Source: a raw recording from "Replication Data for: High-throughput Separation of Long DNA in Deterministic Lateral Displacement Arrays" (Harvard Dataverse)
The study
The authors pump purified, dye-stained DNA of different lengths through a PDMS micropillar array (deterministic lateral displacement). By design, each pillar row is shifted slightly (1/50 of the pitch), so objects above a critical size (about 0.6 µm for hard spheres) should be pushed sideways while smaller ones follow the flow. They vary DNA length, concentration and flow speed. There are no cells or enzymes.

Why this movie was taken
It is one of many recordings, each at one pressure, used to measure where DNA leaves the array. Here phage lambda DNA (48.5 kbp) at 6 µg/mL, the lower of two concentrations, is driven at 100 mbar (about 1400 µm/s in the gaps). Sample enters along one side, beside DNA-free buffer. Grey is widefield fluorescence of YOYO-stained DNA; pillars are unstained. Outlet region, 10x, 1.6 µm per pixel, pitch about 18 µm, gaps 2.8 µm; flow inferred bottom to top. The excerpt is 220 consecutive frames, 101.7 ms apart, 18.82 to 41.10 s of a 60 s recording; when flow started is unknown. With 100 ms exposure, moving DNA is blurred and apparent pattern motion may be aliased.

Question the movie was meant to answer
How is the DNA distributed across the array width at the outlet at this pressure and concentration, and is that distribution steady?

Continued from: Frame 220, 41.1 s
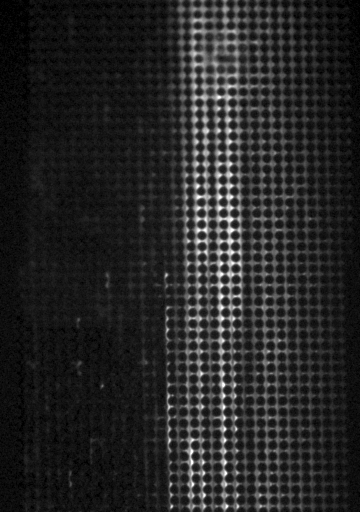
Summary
The system is cell-free polymer physics: flow carries lambda DNA chains through pillar gaps, where shear probably stretches them and pillars may bump them. Throughout, most DNA occupies a band about eight lanes wide, with a sharp edge beside nearly DNA-free buffer and a dim shoulder reaching the opposite margin. Within it, concentrated stretches travel along individual lanes, mostly at 150–300 µm/s, against about 500 µm/s for the fluid and a bright aggregate carried with it. The sharp margin widens by two to three lanes upstream by 24.0 s, a swing that reaches the outlet at about 27 s. A dense core reaches mid-field by 28.8 s and the outlet by 31–32 s, evens out by 33.5 s, and re-forms by 35.1 s. Its narrow peak exits around 36.3 s, the outlet broadens at 39.5 s, and another widening begins upstream by 39.5–41.1 s. Outside the band, isolated DNA creeps along single lanes, pauses between pillars and repeatedly steps into the next lane toward the band.

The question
Largely answered for this excerpt. At 100 mbar and 6 µg/mL, DNA leaves in a broad, asymmetric band just off the midline, with a long dim shoulder. Its centre is steady: the outlet centroid stays within about one lane. Its profile is not: the sharp edge wanders by about 1.6 lanes (narrowest near 19.9 s, widest near 27.1 s), the brightest lane mostly between four neighbours, and single lanes in the band by roughly 10–30% (s.d.). Swings reach the outlet about 2–3 s after passing some 30 rows upstream. Total DNA varies only 5–8%, as expected if lanes fluctuate nearly independently, so a supply surge feeding all lanes at once is not the main cause; uneven supply to particular lanes and collective interactions remain possible. Without the inlet, displacement must be judged by comparison: in sibling recordings at this concentration the band lies nearer the DNA-free side at 10 mbar and against the opposite wall at 2000 mbar, so 100 mbar is intermediate.

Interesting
1. Lanes carry DNA packets at unequal speeds below the fluid's. I am confident of the packets, which can be followed frame by frame, but not of their cause. Elastic DNA waves are known at about four times overlap concentration (400 µg/mL, PMC10893274), so at 6 µg/mL they would need strong local enrichment. Slow lane-to-lane swings are about three times stronger here than at 10 mbar, though blur could hide them at 2000 mbar. Inlet and outlet imaging together, with sparse second-colour tracer chains, would test the causes.

2. Isolated DNA slows, stops for 0.3–0.9 s between successive pillars, then continues in the next lane. All nine clear cases step toward the band, as the zigzag motion of flow-following objects predicts (PMC7770818) and random snagging would not. Confidence is fairly high. Adhesion may lengthen some pauses; arcs are probably blurred paths around pillars. Higher magnification and other coatings would test it.

3. About ten other isolated objects cross the whole field, some 45 rows, in one lane, where flow-following DNA should usually change lane once. The array may therefore hold a mixture of bumped and zigzagging DNA at this pressure. Meanwhile the band's average sharp edge falls back about one lane over 30 rows, so DNA there is not bumped consistently. Confidence is moderate; tracking over several hundred rows with beads of known size would test it.

